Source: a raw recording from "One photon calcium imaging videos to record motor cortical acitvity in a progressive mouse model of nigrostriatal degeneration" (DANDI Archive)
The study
The authors image calcium repeatedly, at several ages, in primary motor cortex (M1) of freely moving control and MitoPark mice during a reach-to-grasp task. MitoPark mice progressively lose nigrostriatal dopamine neurons.

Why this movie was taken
It is one of many recordings in that series, not picked for its content: control mouse ncb1892, 14-week age point. Excitatory neurons in M1 opposite the dominant paw express GCaMP6f (AAV, CaMKII), which brightens as calcium rises when a neuron fires; the file lists layer 5 intratelencephalic (IT) cells. A head-mounted one-photon microscope views the cortex from the side through a prism lens. Left: fluorescence with out-of-focus glow, fixed contrast; any blood vessels look dark. Right: same field, local dF/F minus a 25-pixel blur, zeroed at each pixel's 25th percentile; active neurons should appear as bright spots. The blur removes field-wide changes and can darken areas beside bright spots; motion or vessel-width changes can show at edges. Recorded at 20 Hz, 7 raw frames averaged per frame (0.35 s), 171 frames, 0 to 59.45 s, an excerpt of a longer session. No motion or bleaching correction was applied for this clip. Scale, orientation and reach times are not given.

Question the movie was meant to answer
Which parts of the field show calcium activity during the session, when, and how does it vary over the minute?

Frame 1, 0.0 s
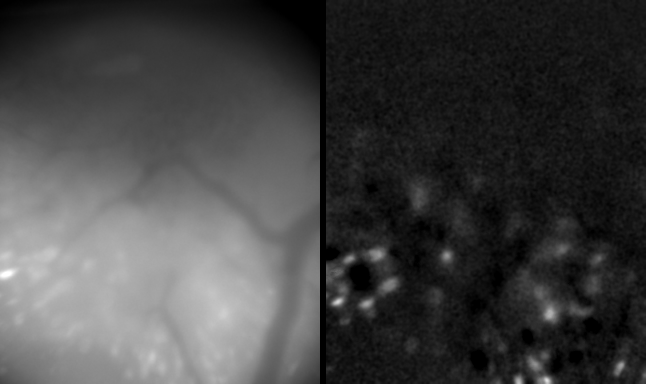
Excitatory neurons in the mouse's motor cortex are being filmed as it moves freely. Layer 5 IT cells, the listed population, send axons within cortex and to striatum; in other work their activity carried the amplitude of forelimb movements, and silencing them made movements slower and smaller (PMC8906739). When such a cell fires, calcium enters through voltage-gated channels and GCaMP6f brightens, then fades over some hundreds of milliseconds or longer, so each spot reports recent spiking, not single spikes. Midbrain dopamine normally tunes this circuit, directly and through basal ganglia loops; this control animal, with that input intact, gives the reference for MitoPark mice.

At the start the population is already partly active. Calcium is above baseline in a cluster of compact, soma-sized spots in one patch and in another group near the thick vessel, with a single isolated cell between them. Softer patches are probably deeper, out-of-focus cells or neuropil. The dark hole amid the first cluster is soma-sized and about 4% below its own baseline in the unsubtracted fluorescence too, so it is probably a cell in a low-calcium state rather than a subtraction shadow; inhibition cannot be told from simple lack of drive. Beyond the branching vessels, tissue shows almost no activity, but it is also dim, so weak expression or poor light could explain this as well as silence. One frame cannot tell whether these cells are firing together, or are linked to a reach.

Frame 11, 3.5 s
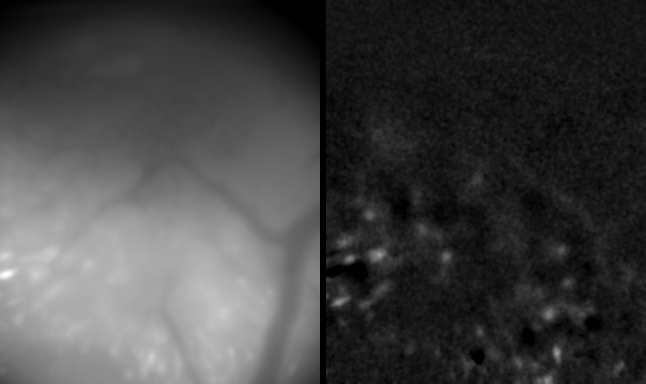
The active population is quieting, but its cells do so on their own schedules, which argues against one synchronous burst. Over these 3.5 s calcium falls in most of the group near the thick vessel and in the softer patches, while the isolated cell between the clusters dims only slightly. That is slower than a single GCaMP6f transient, so these neurons probably kept spiking at a declining rate.

Others are recruited meanwhile. In the first cluster, an elongated signal, probably two neighbouring cells or a soma with its dendrite, strengthens until about 1–1.7 s, then fades. Above that cluster, a cell lights up near 1 s, peaks around 1.7 s and is dim by 2.4 s, closer to a brief burst.

Paired bright and dark vessel edges at 2.4–2.8 s indicate tissue shift, perhaps as the mouse moved, so spot changes then are less reliable. Those edges have largely gone by 3.5 s yet activity remains low, so the decline is probably real.

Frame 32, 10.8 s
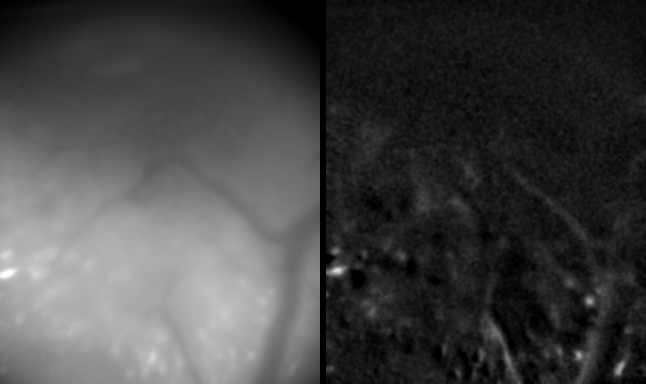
The quieting was only a lull. Within the first cluster, activity passes to different neurons while earlier ones drop out. A cell between that cluster and the isolated neuron lights up by 4.9 s, a pair above the cluster joins by 5.9 s, and another beyond the isolated neuron is clearest near 7 s. Meanwhile the elongated signal fades, and the isolated neuron, active since the start, dims from about 6 s. Most of this patch is quiet by 9.8 s. Such staggered firing suggests changing drive to small subsets, perhaps linked to movement, though behaviour is not shown.

The dim tissue beyond the vessel branches is not silent. Above the first cluster, a broad diffuse patch builds from about 3.5 s, peaks near 6.3 s and fades by 10–11 s, probably out-of-focus cells or neuropil that carry working indicator.

Near the thick vessel, activity lasts longer: the group is active again at 4.9–5.9 s, then a cell beside the vessel stands out from 7 s and is strongest near 9 s, and one across the vessel brightens by 9.8 s.

At 10.8 s the vessels themselves brighten, with dark flanks along the thin branch, pointing to tissue shift or vessel narrowing. The bright streak in the first cluster was already growing in the steadier frames at 9.8–10.5 s, so it is probably a firing cell whose brightness the shift exaggerates.

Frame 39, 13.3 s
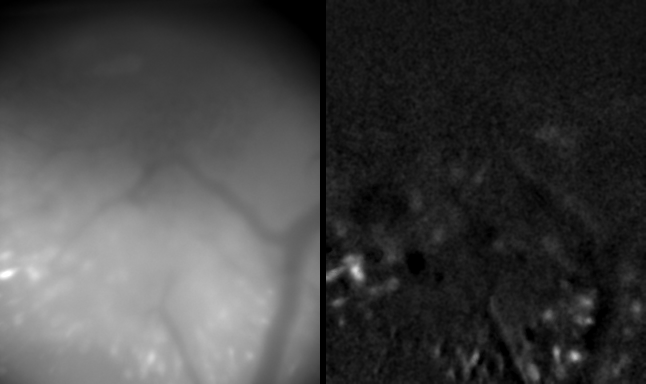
The lull ends with a second wave of recruitment, this time overlapping in both active areas. Activity is low at 11.5 s, once most vessel-edge signal has faded. Then, in the first cluster, a soma at the inner end of the bright streak gains calcium from about 11.2 s, is strong by 12.6 s and stays near its peak at 13.3 s. Two or more neighbours join it by 12.6 s, among them the elongated signal, which returns faintly. A climb of nearly 2 s suggests repeated spiking rather than one brief burst. Near the thick vessel, several cells are also brighter by 12.6 s, while the cell across it dims. The overlap may reflect shared drive, perhaps during movement, but independently driven cells could also coincide.

Beyond the thin vessel branch, a diffuse patch appears by 11.9 s, peaks near 12.3–12.6 s and fades by 13.3 s. It lies apart from the patch that was active there at 4–8 s, so this dim tissue contains responsive indicator in more than one place; the blurred signal suggests neuropil or out-of-focus cells. Edge signal persists along the lower thin vessel, so flecks there remain uncertain.

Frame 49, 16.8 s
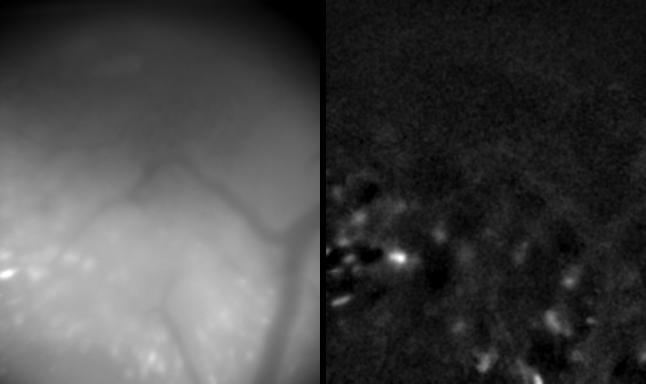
The second wave is not ending together; activity passes from early cells to their neighbours. In the first cluster, the soma that peaked near 13 s loses calcium steadily from about 13.3 s, has lost more than half by 15.0 s and is faint by 16.8 s. Just inward of it, a diffuse patch at 14.0 s condenses into a soma-sized signal by 15.0 s and climbs to be the brightest spot by 16.8 s. GCaMP6f rises much faster than this, so the neuron probably fired repeatedly at an increasing rate, with the early haze perhaps coming from neuropil or out-of-focus neighbours. A separate cell farther inward brightens by 14.0 s and stays moderately active, and more cells above the cluster join from 15.0 s.

Near the thick vessel, the brightest early cell fades after 14.3 s while two others strengthen by 16.1–16.8 s. Parallel turnover in both groups could mean sustained drive reaching changing subsets, or simply cells driven independently. The streak beside the lower thin vessel could still be edge motion. The patch beyond the branch has faded, so that response was brief.

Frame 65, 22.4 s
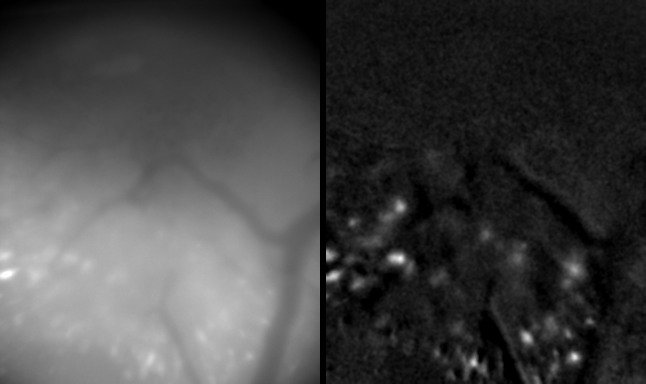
The second wave now settles into sustained activity in several cells, while others join for shorter periods. In the first cluster, the soma that was brightest at 16.8 s stays high throughout, with small dips. Over 5 s of high calcium outlasts an isolated GCaMP6f transient, which suggests continued spiking, although many spots in this clip take a second or two to halve; little vessel-edge signal from 18.5 to 21.3 s argues against motion as the cause. Above it, a cell climbs from 17.8 s, is bright by 19.6 s and holds, joined by softer signal alongside, perhaps neighbours or neuropil. Farther out, another cell flares near 20.3 s and soon fades. Between the two areas, another cell rises more gradually, peaks near 20.6 s, then declines.

Near the thick vessel, recruitment is broadest at about 19.3–19.6 s, when several somata are bright together, and then partly recedes. Overlap without a shared end fits cell-specific firing, with or without some common input.

At 22.4 s the thin vessels darken sharply, indicating tissue shift or vessel widening. Streaks in the lowest group are therefore unreliable. The cell beside the thick vessel was already brightening at 21.3 s, so its rise is probably partly real.

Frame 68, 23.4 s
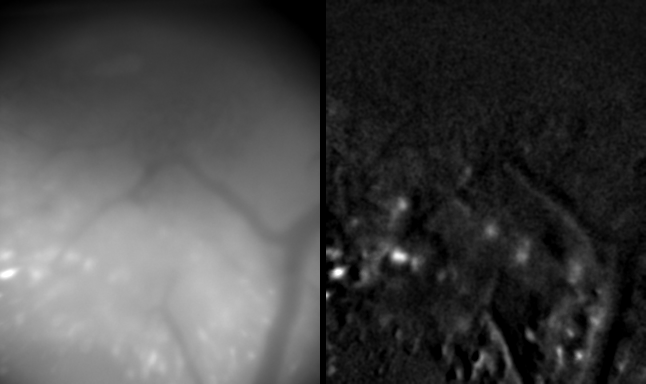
Several M1 neurons keep their calcium high while the tissue around them shifts, so the second wave outlasts this second of movement. The dark thin vessels seen at 22.4 s have almost vanished by 23.1 s, then return at 23.4 s as paired bright and dark edges, with the bright edge where the branch was dark. A reversal this fast favours tissue rocking over the vessel widening I also offered, perhaps as the mouse moved.

The steadiest frame, 23.1 s, is the best guide to firing. The long-active soma in the first cluster is still bright there, as is the cell above it, which suggests continued spiking. Two cells between the active areas hold their signal and become slightly clearer, though sharper focus could contribute. Near the thick vessel, one lower soma dims through 22.7 and 23.1 s, so its firing probably slowed. The vessel-side cell's sharper drop at 23.4 s coincides with the shift, so it cannot be read as silencing.

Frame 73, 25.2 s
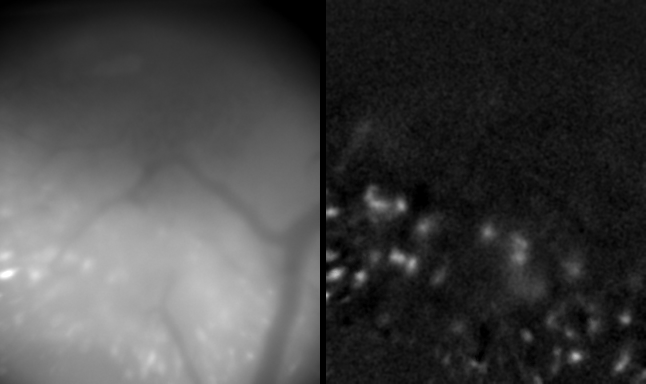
With the tissue steady again, the second wave is seen to be still recruiting neurons rather than ending. Vessel-edge signal is nearly gone by 24.1 s. Above the first cluster, a haze beside the already active cell then sharpens into a curved signal, bright by 24.8 s and stronger at 25.2 s. It spans several soma widths, so it is probably neighbouring cells firing together, or a soma with a bent process. A cell just inward of it rises steadily from 24.1 s, and another at the cluster's outer edge appears by 25.2 s. Meanwhile the long-active soma dims somewhat and its inner neighbour nearly matches it, probably a shift in firing between them.

The two cells between the areas stay active, and a diffuse glow grows beside one, probably neuropil or deeper cells. Near the thick vessel, several somata on both sides are distinct, showing that activity there persisted through the movement. Drive therefore remains broad, but the newest recruitment is concentrated around the first cluster.

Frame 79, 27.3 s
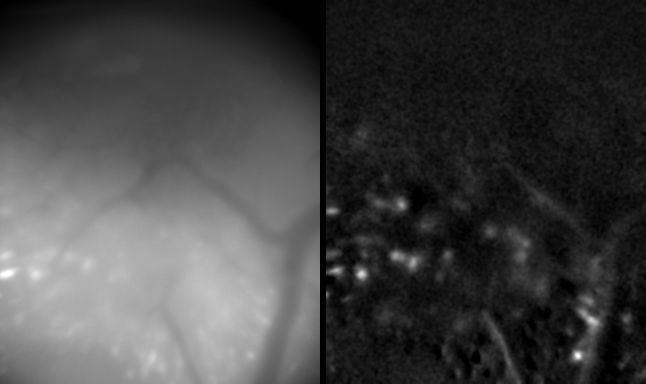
Recruitment now swings back toward the thick vessel, while the newest activity above the first cluster proves short-lived. Beside the vessel, a haze at 25.9 s resolves into neighbouring soma-sized signals by 26.2–26.6 s, which are still climbing at 26.9–27.3 s. Because vessel-edge signal is weak at 26.6 s, this is probably real firing that built up over more than a second. A lower soma nearby stays bright throughout, whereas the cell across the vessel dims, so even close neighbours are driven differently. The isolated neuron, silent through most of the wave, also gains calcium steadily over these 2 s.

Above the first cluster, the curved signal fades in its outer part while its inner cell stays bright, which favours separate neurons over one soma with a bent process. Within the cluster, the long-active soma and its inner neighbour persist, and an outer cell strengthens by 26.9 s. The two cells between the areas and their diffuse glow decline gradually, suggesting weakening local drive.

At 27.3 s thick and thin vessels brighten together, indicating tissue shift or vessel narrowing, so vessel-side detail is unreliable then.

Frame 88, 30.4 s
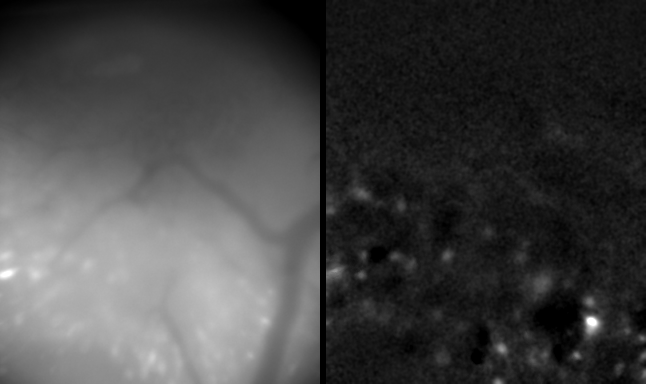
The second wave is now winding down across most of the first cluster, leaving activity concentrated in fewer neurons near the thick vessel. The long-active soma, its inner neighbour and the inner cell of the curved signal lose calcium stepwise from 28.0 s and are faint by 30.4 s. Vessel-edge signal is weak at both 28.7 and 30.4 s, so the loss is probably a real fall in spiking. The isolated neuron goes the other way at first, gaining calcium until about 29 s before dimming slightly.

Beside the thick vessel, one soma outlasts its neighbours. It strengthens from 28.0 s and is still intense at 30.4 s, when the tissue is steady again, while the lower soma fades after 28.3 s. The dark hollow next to it is probably largely blur subtraction, not inhibition.

Between the areas, the diffuse glow that I said was declining rebounds by 28.0 s and outlasts the nearby somata, suggesting a deeper cell or neuropil. Beyond the thin branch, the diffuse patch seen near 12.6 s returns weakly from about 28.3 s and holds, so that dim tissue can also be active for seconds. Spots near the lower thin vessel at 30.4 s follow tissue shift at 29.4–30.1 s but stay bright in this steady frame, so some recruitment there is probably real.

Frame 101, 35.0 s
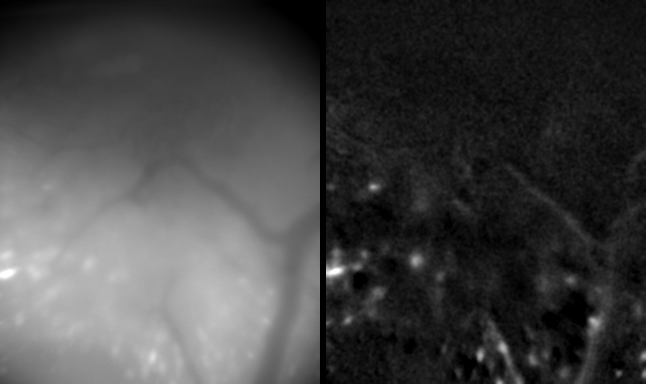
Activity is shifting again: neurons that outlasted the second wave quiet down while nearby cells and the first cluster are re-engaged. Beside the thick vessel, the persistent soma loses calcium over about 3 s and is clearly dimmer at 33.6 s, when vessel-edge signal is weak, so its spiking probably slowed rather than stopped abruptly. The diffuse glow peaks near 32 s, then fades, while a compact soma beside it appears at 31.8 s, peaks near 33.6 s and declines. Their different timing suggests separate sources.

The isolated neuron fades by 33.6 s, but a cell between it and the first cluster rises from 33.2 to about 34.3 s and stays active. An elongated signal within that cluster begins to re-form by 31.1 s, outer end first, and persists, with a cell above it joining by 34.3 s, probably renewed local drive. Beyond the thin branch, the faint diffuse patch also persists.

Vessels brighten at 31.8, 32.9 and 35.0 s, probably from tissue shifts. Spots near the lower thin vessel persist through the steadier 33.6–34.3 s, supporting real recruitment there.

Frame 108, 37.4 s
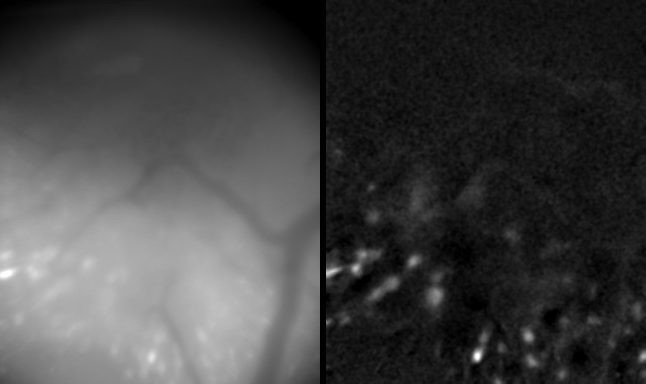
Renewed drive now spreads inward from the first cluster, while near the thick vessel firing changes hands. The steadiest frames, 35.7 and 37.4 s, bracket tissue shift at 36.4–37.1 s, so their comparison best reflects firing. Inward of the cluster, a soma barely visible at 35.7 s gains calcium through 37.4 s, suggesting accumulating spikes rather than one burst. It lies well below the isolated neuron, which stays quiet, so it is a different cell. Its small neighbour is clear at 35.7 s and then weakens, so the two are driven differently.

Within the cluster, the elongated signal lengthens into two lobes, which favours two neighbouring cells over one soma with a dendrite. The very bright outer source dims as cells beside it persist. Above, one cell fades and another appears at 37.4 s.

The vessel-side soma, still bright at 35.7 s, is faint by 37.4 s, the end of a slow decline, probably because its firing fell. A cell at the inner edge of that group rises from 36 s to become its brightest, and one across the thick vessel is active too. Near the lower thin vessel, activity passes between neighbours. The arch above the cluster probably reflects vessel-edge motion, since it disappears when the tissue steadies.

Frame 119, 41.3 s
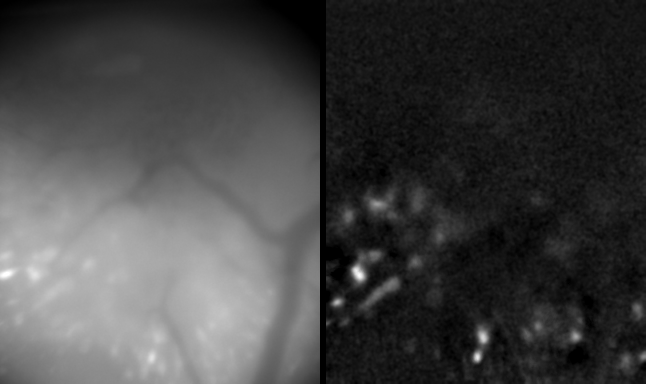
Renewed activity moves outward from the inward neurons and recruits a fresh group above the first cluster. The inward soma that gained calcium up to 37.4 s dims from about 38 s and is faint by 41.3 s, so its renewed firing was brief. The cluster's very bright outer source goes dark by about 38.5 s. Beside it, a compact soma, at the site that was active near 13 s, strengthens by 38.1–38.8 s and stays bright through 41.3 s, well beyond a single GCaMP6f transient, so it probably kept spiking. Above it, several cells emerge by 40.6 s and are clearly brighter at 41.3 s, when vessel-edge signal is weak, supporting real recruitment.

The elongated signal now looks like one smooth rod, which weakens my two-cell reading; a soma with its dendrite is again plausible.

Near the lower thin vessel, a second soma joins its persistent neighbour by 40.6–41.3 s. Toward the thick vessel, a small cell climbs steadily from about 38 s and stands out amid haze, probably neuropil or deeper cells, while one across the vessel peaks near 39.5 s. Both areas are therefore active again, through partly different neurons.

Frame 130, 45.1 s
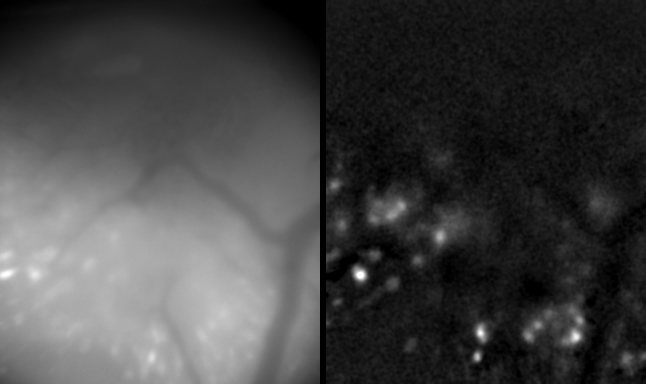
M1 activity broadens again: both areas build up together over about 3 s while some earlier cells drop out. Above the first cluster, a haze grows through 43.4–43.7 s, when vessel-edge signal is weak, then resolves into several neighbouring somata by 45.1 s. Inward of them, a soma strengthens from 42.7 s and stays active; the glow around it is probably neuropil or deeper cells. Near the thick vessel, the hazy group becomes an arc of distinct somata. This slow, parallel rise suggests repeated spiking and could reflect shared drive, though chance overlap is possible and sharper focus may help separate the cells.

The cluster's compact soma remains bright, while the elongated signal peaks around 42.0–42.7 s as a round head with a thin tail, then both parts fade. That favours a soma with its dendrite over two cells.

Beyond the thin branch, in the angle it makes with the thick vessel, a diffuse patch appears by 44.1 s and grows, showing responsive tissue at another place there. The thick vessel darkens slightly at 45.1 s, so spots along its edge are less certain.

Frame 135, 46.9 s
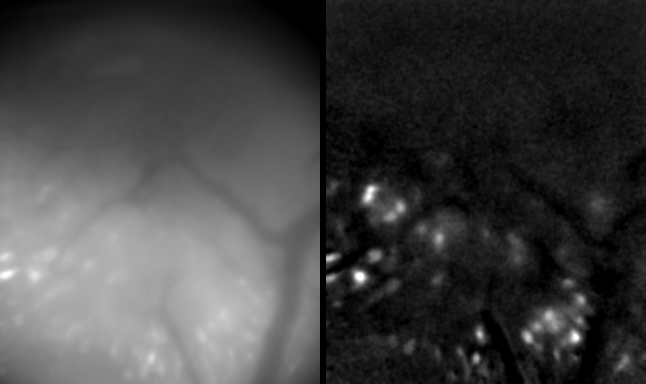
The joint build-up continues, with new cells joining both areas while earlier ones stay active. At the outer edge of the group above the first cluster, a faint signal at 45.5 s is bright by 45.8 s and stronger by 46.2 s, then holds. Its two touching lobes are probably neighbouring cells firing repeatedly. The group's inner somata persist, so it is expanding rather than handing activity over. A source at the cluster's outermost edge brightens as well. Beside the thick vessel, the arc fills in and more cells appear along the vessel by 46.9 s. Between the areas, a soft new patch persists from 45.8 s, probably neuropil or deeper cells, while the inward soma dims somewhat.

The vessels darken from 45.8 s, ease slightly at 46.5 s and darken again, and by 46.9 s they look about 4% wider or more. Raw fluorescence beside the thin branch and in the dim tissue beyond falls 1–2% by then, so brighter neuropil alone does not explain it; vessel widening from activity-driven blood flow or the small tissue shift could. The dimming soma beside the lower thin vessel is therefore uncertain, as are flecks nearby. Beyond the thin branch, the diffuse response peaks near 45.8 s and fades.

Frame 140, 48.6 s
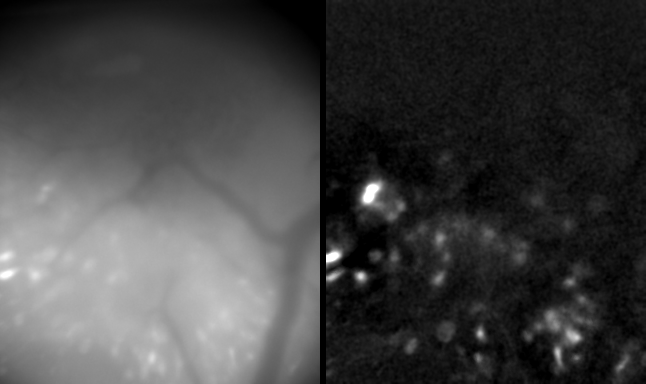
The joint build-up starts to break apart: calcium becomes concentrated in a few very bright neurons while many of their neighbours quiet. At the outer edge of the group above the first cluster, the two-lobed signal strengthens steadily from 47.6 s and reaches the top of the display range by 48.6 s, whereas the inner somata dim. A source at the cluster's outermost edge climbs just as high. These cells are therefore driven differently from close neighbours and are probably firing at an increasing rate. Within the cluster, the compact soma loses calcium and the last trace of the elongated signal disappears.

Between the areas, one inward soma weakens as another below it gains calcium from 47.6 s, and a faint neighbour emerges toward the thick vessel. Beside that vessel the change is mixed: several somata dim as others rise, including a lower, elongated one that brightens by 47.9 s and a wall-side one from about 48 s. A broad, faint disc near the lower thin vessel is probably an out-of-focus cell.

The vessels return smoothly toward baseline over about 1.5 s, slower than the earlier rocking. Recovery from widening or slow tissue drift could both fit, so small changes along their edges remain uncertain.

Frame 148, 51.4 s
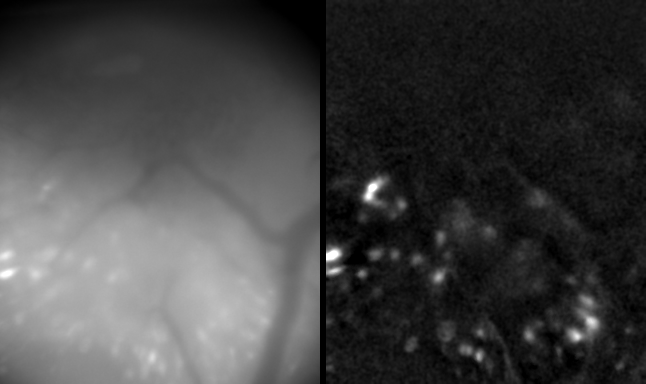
The concentrated activity is now redistributing: the dominant outer pair quiets while neighbouring neurons take up firing in both areas. Above the first cluster, the pair peaks near 49.3 s and then declines, a fall the display limit hides until about 51 s, so several seconds of probable repeated spiking are waning. The equally bright source at the cluster's outermost edge follows the same course slightly later. Inward of the cluster, a soma barely visible at 50.0 s gains calcium steadily, joining a row of moderately active cells; the lower inward soma holds its signal until about 51.1 s.

Beside the thick vessel, activity moves toward the vessel wall. A cell there that began rising about 48 s is strong by 50.4–51.1 s as the group's inner part fades, and one cell at its inner edge stands out by 51.1 s. Because vessel-edge signal is still weak then, this is probably real turnover among close neighbours.

Between the areas, a soma fades into spreading haze, probably neuropil or deeper cells. Edges along both thin branches at 51.4 s indicate tissue shift, so the two bright spots beside the lower branch may not be new firing.

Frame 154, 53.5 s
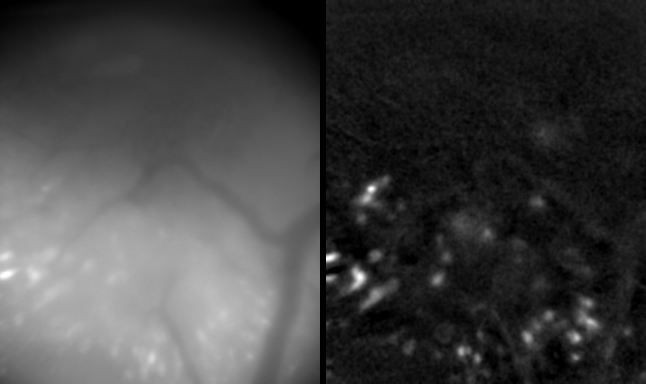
The first cluster is re-engaged as its inward row of cells quiets, so firing moves back outward among neighbours. A soma there gains calcium from 52.5 s and becomes a strong, forked signal by 53.5 s, probably overlapping cells or a soma with processes. Beside it, what is probably the earlier elongated source reappears as a rounded patch and lengthens into a rod by 53.2 s; this fits a soma with its dendrite, though two cells remain possible. Both rise over about a second, suggesting accumulating spikes. The innermost cell of the row has nearly gone by 52.8 s, while the lower inward soma persists. The outer pair above the cluster keeps declining.

Near the thick vessel, wall-side cells weaken as an inner arc re-forms from 52.8 s, another local handover. The two spots beside the lower branch outlast the edge signal, weak by 52.8 s, so they are probably active cells. Faint edges return at 53.5 s, so the diffuse patch beyond the thin branch then is only tentatively neural.

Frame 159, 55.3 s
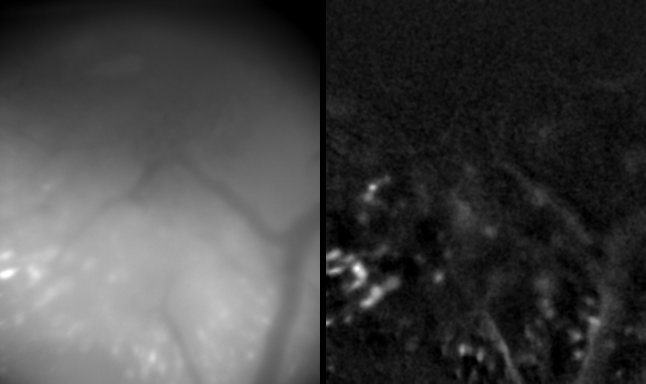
Firing is now concentrating in the first cluster while the vessel-side group quiets. The forked source stays intense, and the rod beside it strengthens from 53.9 to about 54.6 s, suggesting sustained spiking. The rod's inner end swells into a rounded lobe beside a brighter outer body. Two thick lobes tip the balance back toward neighbouring cells, though a soma with a thick dendrite remains possible. A small cell above them fades by 54.6 s, and the lower inward soma and outer pair dim more slowly.

Near the thick vessel, the re-formed inner arc loses calcium from 54.2 s, before the vessel brightens clearly at 54.9 s, so its early decline is probably real. Beyond the thin branch, the diffuse patch holds through 54.2 s, then fades. Its presence at 53.9 s, with little edge signal, strengthens the neural reading.

The lower thin vessel brightens first, then the thick one and the other branch, over about a second. Narrowing or slow tissue drift could explain this, leaving wall-side cells uncertain by 55.3 s.

